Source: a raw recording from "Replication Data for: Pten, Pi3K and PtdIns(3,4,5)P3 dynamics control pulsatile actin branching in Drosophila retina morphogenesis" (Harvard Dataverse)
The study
The authors film living Drosophila retinas (pupal, inferred; exact age not recorded), comparing wild-type eyes with eyes altered in Pten, Pi3K or Rac, using reporters of junctions, F-actin, myosin II, PIP3 and related proteins. General knowledge: Pi3K makes the membrane lipid PIP3 and Pten removes it; each ommatidium has four cone cells inside two primary pigment cells, surrounded by lattice cells and bristles.

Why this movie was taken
It is one of several recordings of PIP3 in pten3 mutant eyes (EGUF method), for comparison with wild type and other genotypes. Single panel, face-on confocal view. Grey is tGPH, a GFP-tagged PH domain that senses PIP3; the archive also lists Shotgun::Cherry (E-cadherin), but the file has one channel, inferred to be tGPH. 60 frames, 60 s apart, 0 to 59 min (frames 1-60 of the acquisition); 0.115 µm per pixel before downscaling. No stimulus is recorded. Stacks were z-aligned, smoothed, projected and drift-corrected, so depth is lost and black margins are padding. The eye is curved and the slab thin: dark edges, changing visible area or fading may be focus drift or bleaching. Brightness cannot be compared between movies.

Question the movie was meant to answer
Without normal Pten, where is the PIP3 sensor signal in the retinal cells, and does it or cell shape change over an hour?

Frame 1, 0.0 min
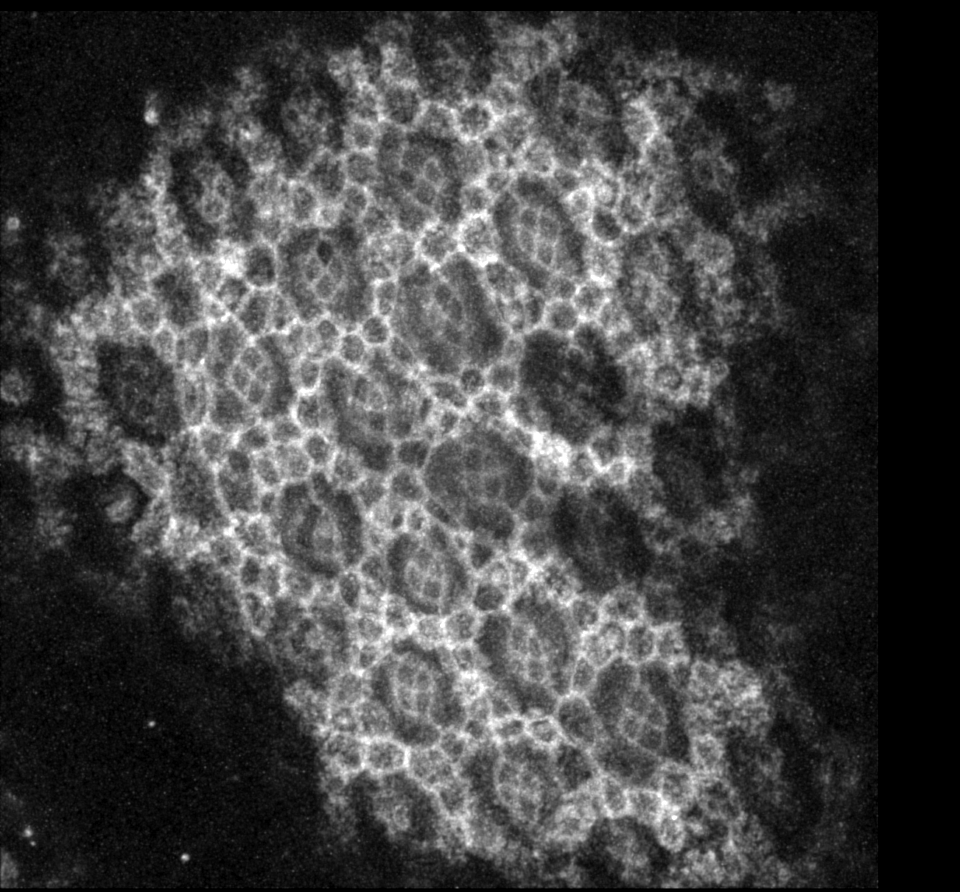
This is the apical surface of a fly eye epithelium in which Pten, the phosphatase that removes PIP3, is mutated. Each ommatidium has four cone cells gathered in a cluster, wrapped by two large primary pigment cells, and small lattice cells with bristle groups fill the space between units. Normally Pi3K makes PIP3 at the plasma membrane and Pten limits it. PIP3 recruits PH-domain proteins and can act through Rac on the actin that shapes cell contacts. tGPH reports this balance by moving from cytoplasm to membrane, so the movie asks where PIP3 sits without normal Pten and whether it fluctuates.

At the start, the sensor is strongest around the lattice cells, whose contacts form a nearly continuous network. Cone cells show finer outlines, while primary cells have a dim interior. Some signal remains inside cells, as expected for unbound sensor. Each contact contains two opposed membranes, so part of its brightness may be membrane density rather than PIP3.

Many lattice cells are rounded and lie two or more abreast between ommatidia, rather than in the single file of a mature wild-type lattice. That could reflect the mutation or an earlier pupal age; this frame cannot separate them. Dim peripheral ommatidia probably lie outside the focal slab.

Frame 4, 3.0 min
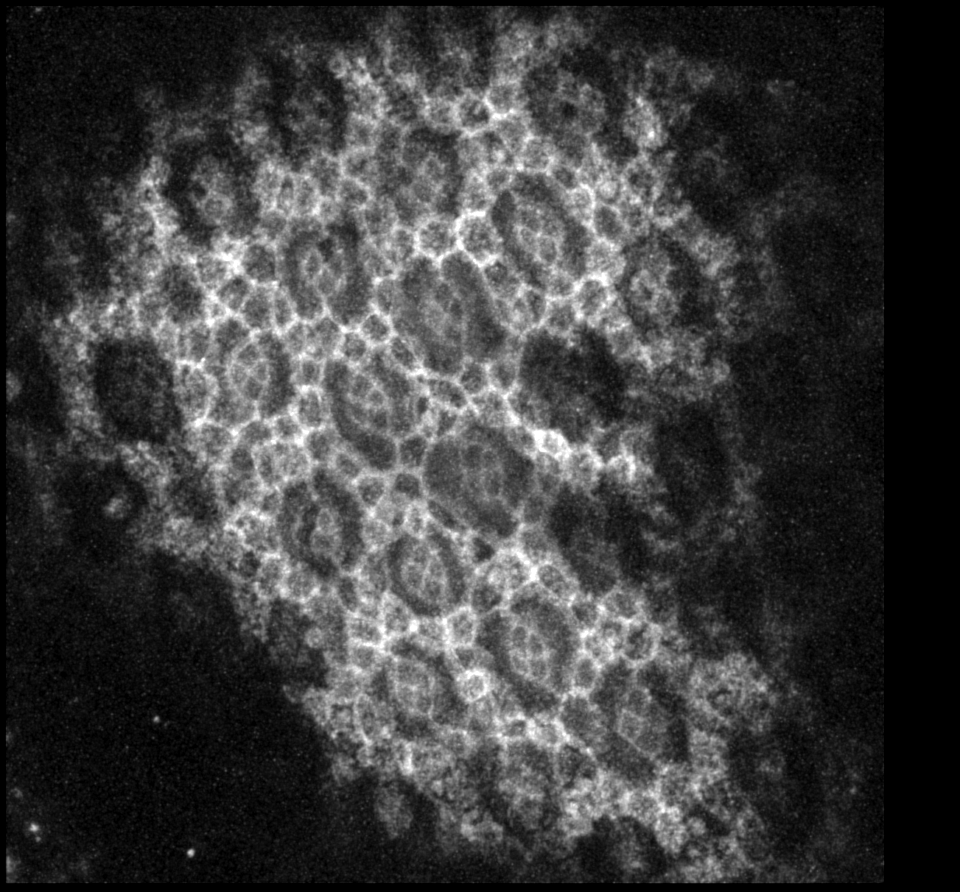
The mutant epithelium keeps its architecture over these three minutes. Central cone-cell clusters stay wrapped by their primary cells, lattice cells remain crowded between ommatidia, and I see no clear neighbour exchange or cell loss. The sensor still marks lattice contacts most strongly, so this membrane-associated pattern persists for minutes, as expected if PIP3 is being held at the membrane without normal Pten.

One small cell between the lower ommatidia goes from a grainy patch to a distinct bright ring. PIP3 could have risen locally at its contacts, but the slab could equally have moved from its apical cap to its sides. The second reading fits the nearby margin, where cells lose their outlines and become grainy, probably because the slab now grazes their apical membrane. If so, sensor also sits on the free surface, not only at contacts. Small shifts in lattice-cell outline are therefore not yet secure evidence of contraction or expansion.

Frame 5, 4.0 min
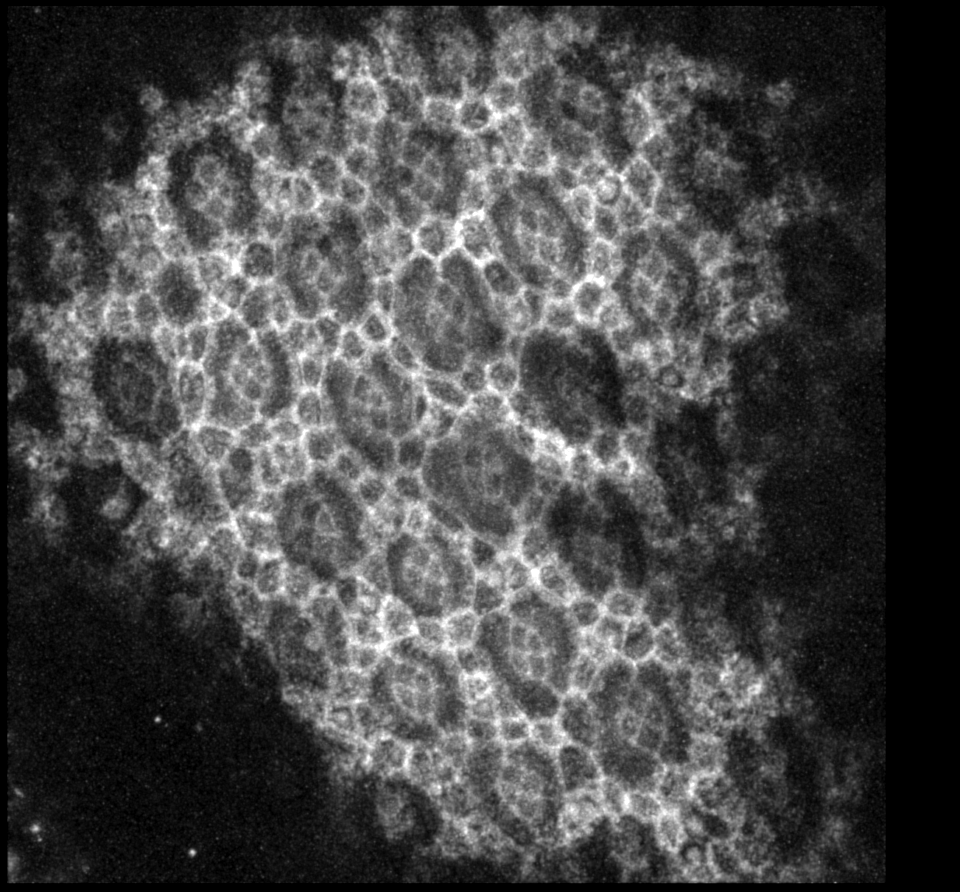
The mutant retina holds its cell arrangement, and its PIP3 sensor stays membrane-associated at a slightly different depth. Around the margin, lattice cells that were grainy patches now show ringed outlines, and the left-hand ommatidium, almost blank before, reveals faint cone-cell contacts. Many cells gain outlines together within a minute while some central cone-cell outlines blur, which fits a slab cutting deeper into the domed eye far better than a wave of PIP3 synthesis.

The sensor therefore probably lies on both the free apical surface and the lateral membranes of lattice cells, as might be expected if PIP3 is not efficiently removed. Primary cells remain dim inside, whereas the smaller lattice cells pack more membrane into each area, so their brightness need not mean more PIP3 per membrane.

The small cell I described as becoming a bright ring is a grainier patch again, so that was no sustained PIP3 rise, and my cap-to-sides explanation fits poorly with a slab that was then shallower.

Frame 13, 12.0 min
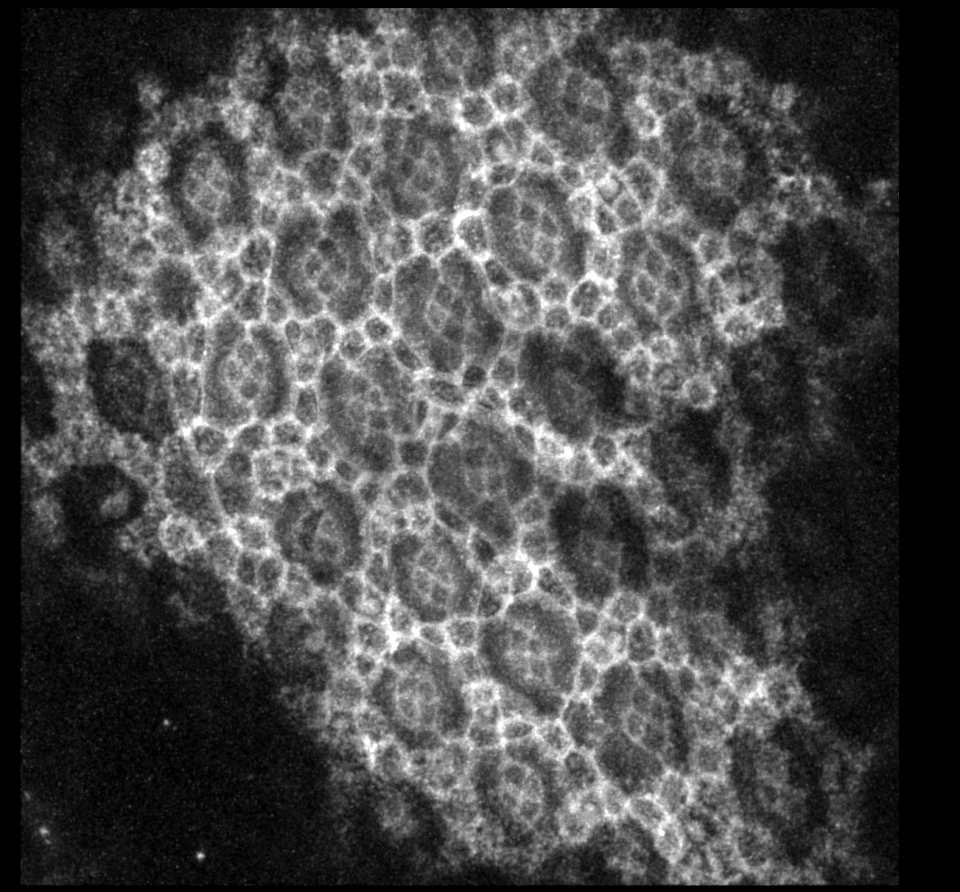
The mutant retina keeps PIP3 sensor on its membranes through these eight minutes, with no sustained release into the cytoplasm and no tissue-wide pulse. In the upper-right ommatidium, a hazy patch resolves into distinct cone cells, and nearby lattice cells gain outlines. This comes in fits and starts and affects neighbouring cell types together, so a changing optical section explains it better than new PIP3 synthesis.

Some differences between neighbours do persist. One small lattice-region cell left of the right-hand ommatidium keeps a bright rim throughout, though its outline changes from rounded to somewhat elongated. Its membranes may hold more PIP3, or may simply run steeply through the slab. Other small cells look darker or larger for a minute or two and then revert. Contact pulsing is known in wild-type lattices, but depth flicker could produce the same here.

One lower-left ommatidium carries a dark crescent along one side of its cone-cell cluster. It has been there since the first frame and keeps its place and depth, so it is a fixed feature: probably one cone cell that is recessed or holds less sensor, not a cell being lost.

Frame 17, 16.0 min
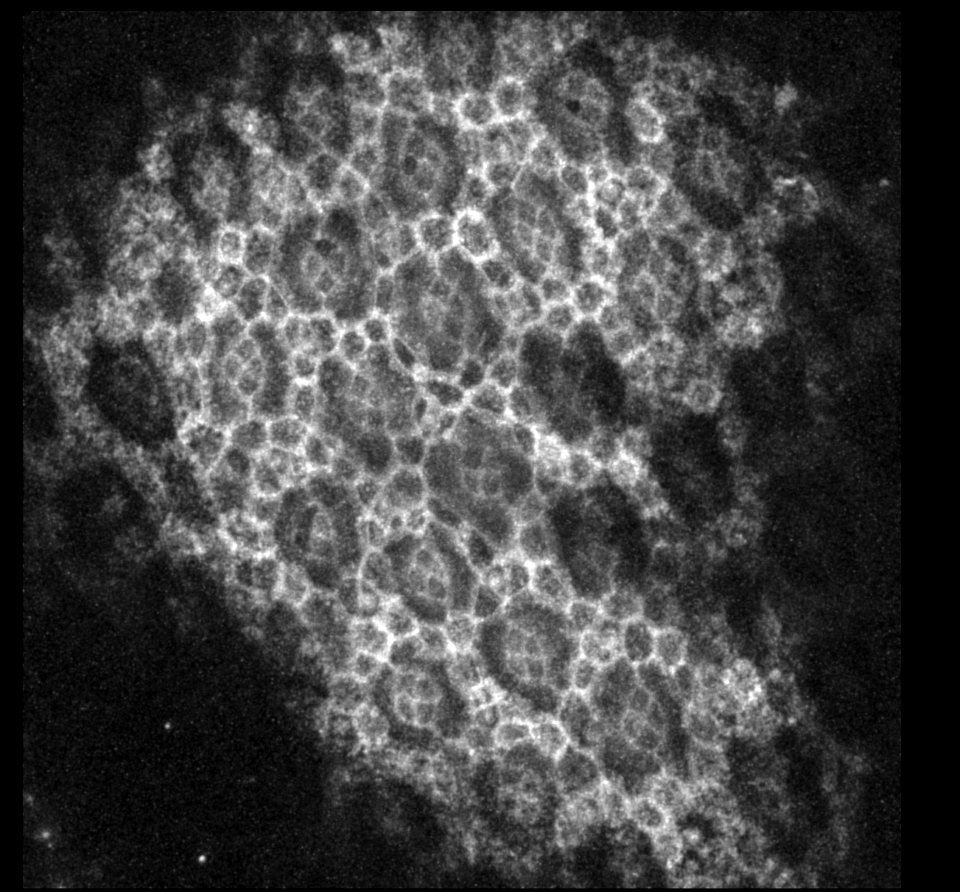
The Pten-mutant retina still holds its PIP3 sensor on lattice membranes, and one lattice contact is now remodelling. At the retina's centre, the bright contact between two small lattice cells shortens to about half its starting length by 16 min, bringing four cells toward a common point. Other contacts around it keep their length, so this is a local change rather than a new section; tension along the contact could drive it, but myosin is not shown here.

At the left margin, lattice cells, primary cells and cone cells dim together in the last minute, while central contacts stay sharp. That points to the domed edge leaving the slab rather than PIP3 being lost.

One small cell between the two left-hand ommatidia brightens from a blurred patch to a box-like shape and ends as a distinct ring around a darker centre. Local PIP3 enrichment or a change in cell shape is possible, but a small cell whose sides enter the slab would look similar.

The dark crescent in the lower-left cone-cell cluster persists unchanged. Dark spots in three upper cone-cell clusters, also present from the start, each seem to sit where one of the four cone cells belongs, so cone cells within a cluster probably differ stably in height or surface sensor.

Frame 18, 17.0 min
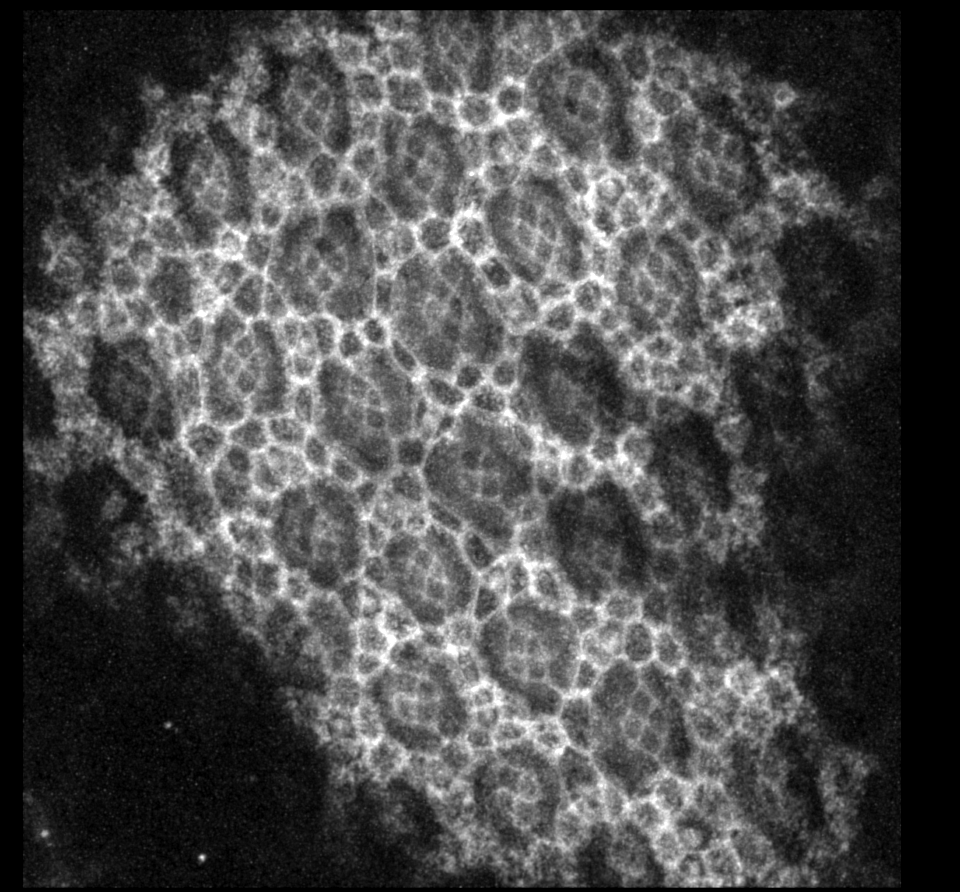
The mutant retina shows the same membrane-held PIP3 sensor, now cut at a deeper level again, rather than a new burst of PIP3. Within one minute, grainy lattice cells along the left and upper margins resolve into rings, two hazy upper-left ommatidia reveal cone-cell contacts, and a more central one does the same. Lattice, primary and cone cells all sharpen together, and the left-margin dimming reverses, so that loss was indeed optical.

The deeper section traces thin sensor-bearing borders around several primary-cell pairs, suggesting that their lateral membranes carry sensor too while their interiors stay dim.

The shortening contact at the retina's centre is now close to a point. It changes little with the jump in depth, which supports real contact shrinkage.

The small box-like cell between the left-hand ommatidia returns to a bright, grainy patch. I earlier treated its ring as a possible local enrichment; it now looks reversible, so neither lasting PIP3 enrichment nor lasting shape change is supported. The dark spots in the upper cone-cell clusters lose a little contrast but stay in place, as expected of stable differences between cone cells. I see no clear cell loss.

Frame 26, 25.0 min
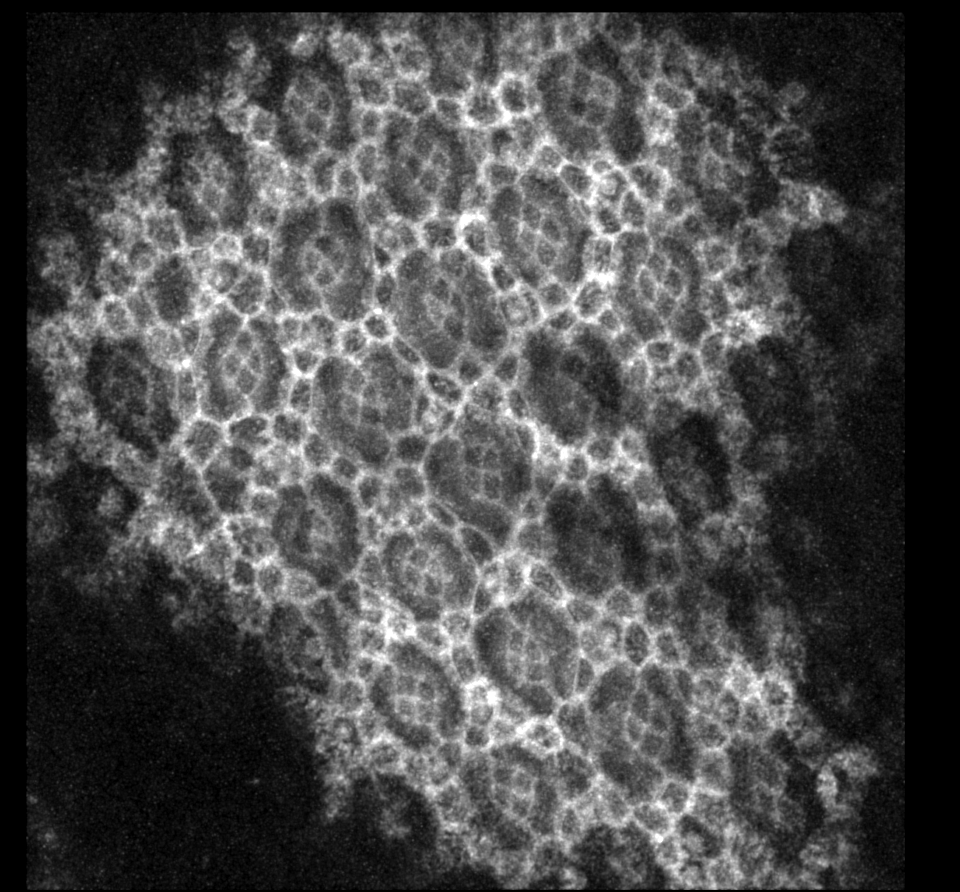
Four cells now meet at one point in the lattice at the retina's centre. The contact that was shortening between two small lattice cells has collapsed by about 19 min, and from then to 25 min those two cells, a third lattice cell and a primary pigment cell share a bright four-way vertex. Cells changing neighbours pass through such a vertex in other fly epithelia (PMC5703647), where they may go on or turn back. The bright point need not mean more PIP3, since four cells' membranes converge there.

Elsewhere the mutant retina continues to hold its sensor on membranes, with no tissue-wide rise or fall and no clear cell loss. Cone-cell contacts become crisper in several separate ommatidia, most clearly in a left-hand unit from about 22 min, so their membranes plainly carry sensor as well. Its right-hand neighbour does not sharpen in step, and the upper-right ommatidium becomes grainy, so uneven depth across the domed surface is likelier than coordinated PIP3 synthesis.

Between the two left-hand ommatidia, a shared lattice contact becomes a bright bar around 21-22 min, then a compact node by 25 min. It may also be shortening, but a tilting contact would look similar.

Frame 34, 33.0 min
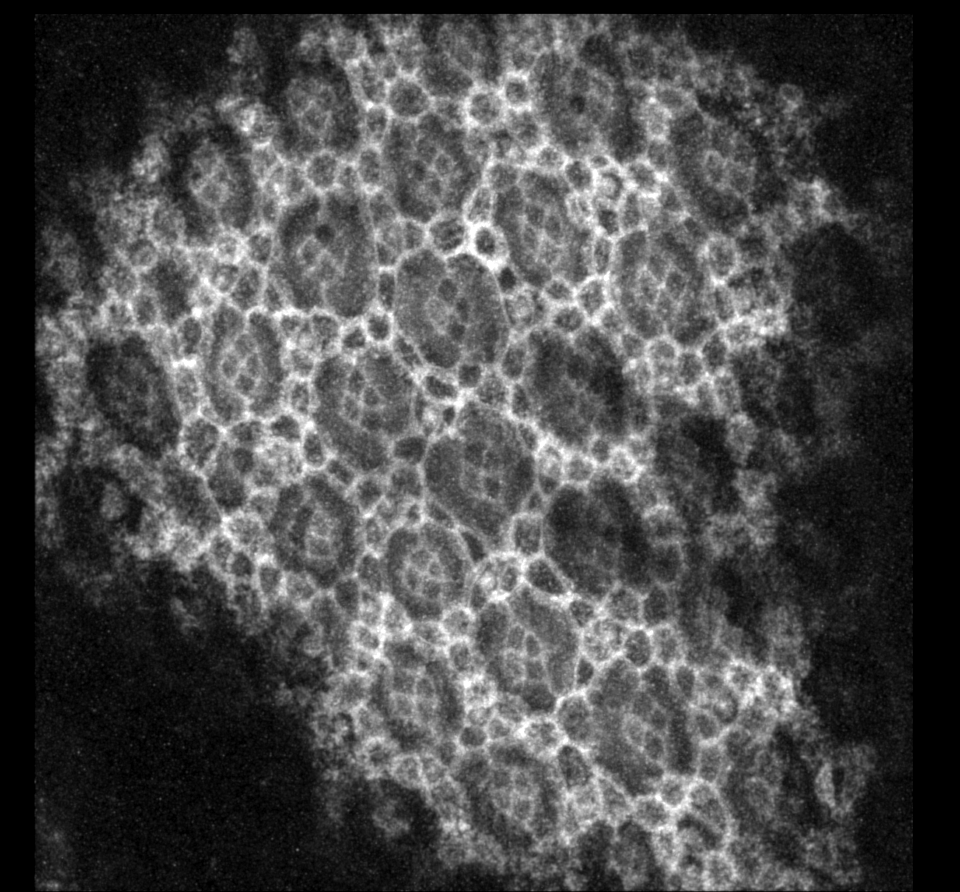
The lattice at the retina's centre completes a neighbour exchange. The four-way vertex opens at about 32 min, and by 33 min a lattice cell has gained a new, bright contact with the primary pigment cell, separating the two lattice cells that used to touch. Trading a contact between lattice cells for one with a primary cell is the kind of step that sorts lattice cells into single file in wild-type eyes (PMC1950886), so such sorting can still occur without normal Pten.

The small cell between the upper-central ommatidia narrows: its apical outline shrinks by about a fifth and its interior darkens, while its left-hand neighbour expands by a similar share. Its border was already thick and bright on one side from the start; that brightness now closes into a ring and peaks modestly near 32 min. Contraction would gather membrane there, so PIP3 need not have risen.

Below the left-hand ommatidium, a lattice-region patch fills with signal, peaks near 29 min, then becomes grainier, probably a brief view of sensor-rich apical membrane or a short PIP3 increase. The contact I saw becoming a node is a bar again at 29 min, so it was not shortening steadily. The dark spots in the upper cone-cell clusters persist. I see no clear cell loss.

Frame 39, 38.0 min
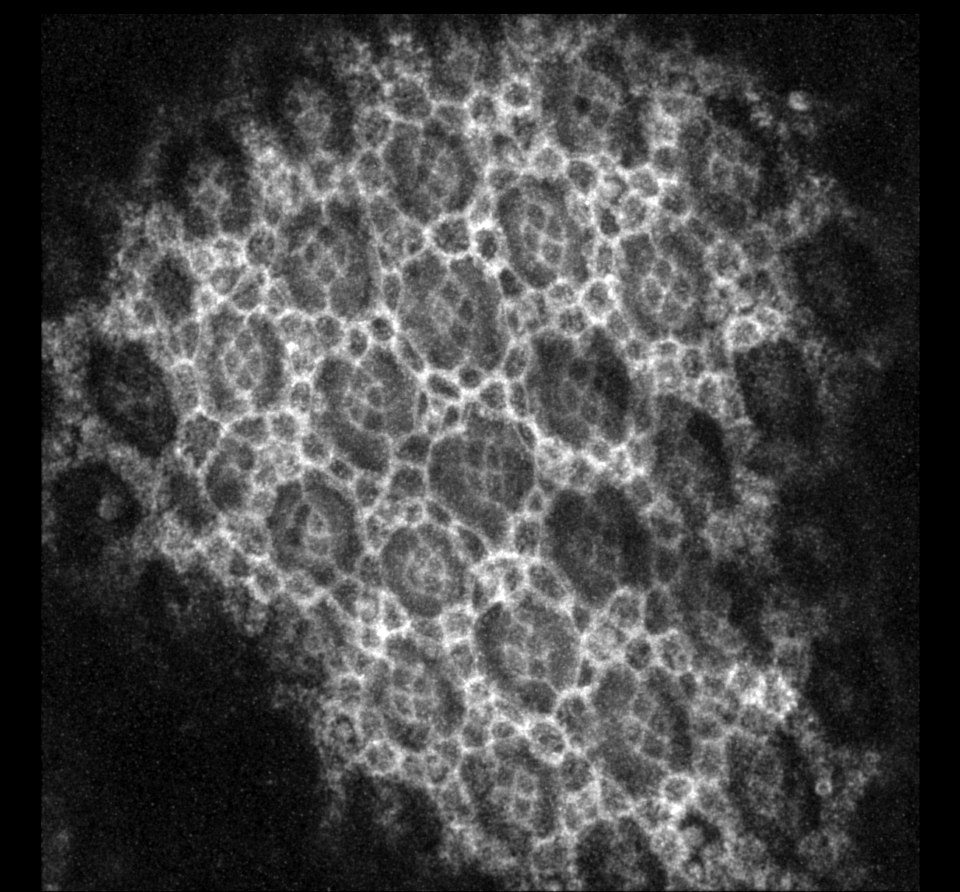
The neighbour exchange at the retina's centre holds, and the lattice there keeps remodelling. The new contact between lattice cell and primary cell persists through these five minutes, while the inserted lattice cell's next contact, with one of the two cells it separated, shrinks to less than half its length by 38 min. A new arrangement that outlasts several changes of optical section is real remodelling rather than depth flicker.

The small cell between the upper-central ommatidia keeps its narrow shape and dark centre, and its rim eases back from its peak near 32 min to about the level it had before or slightly below. That peak was therefore a modest swing on a border that was always bright, perhaps a contact pulse that relaxed, or sides that tilted in the slab.

At the upper-left margin, lattice, primary and cone cells dim together, mainly after 35 min, while contacts farther inside stay sharp. This again fits the domed edge leaving the slab rather than PIP3 loss. The dark crescent in the lower-left cone-cell cluster is still in place, a stable feature of that cluster. I see no clear cell loss.

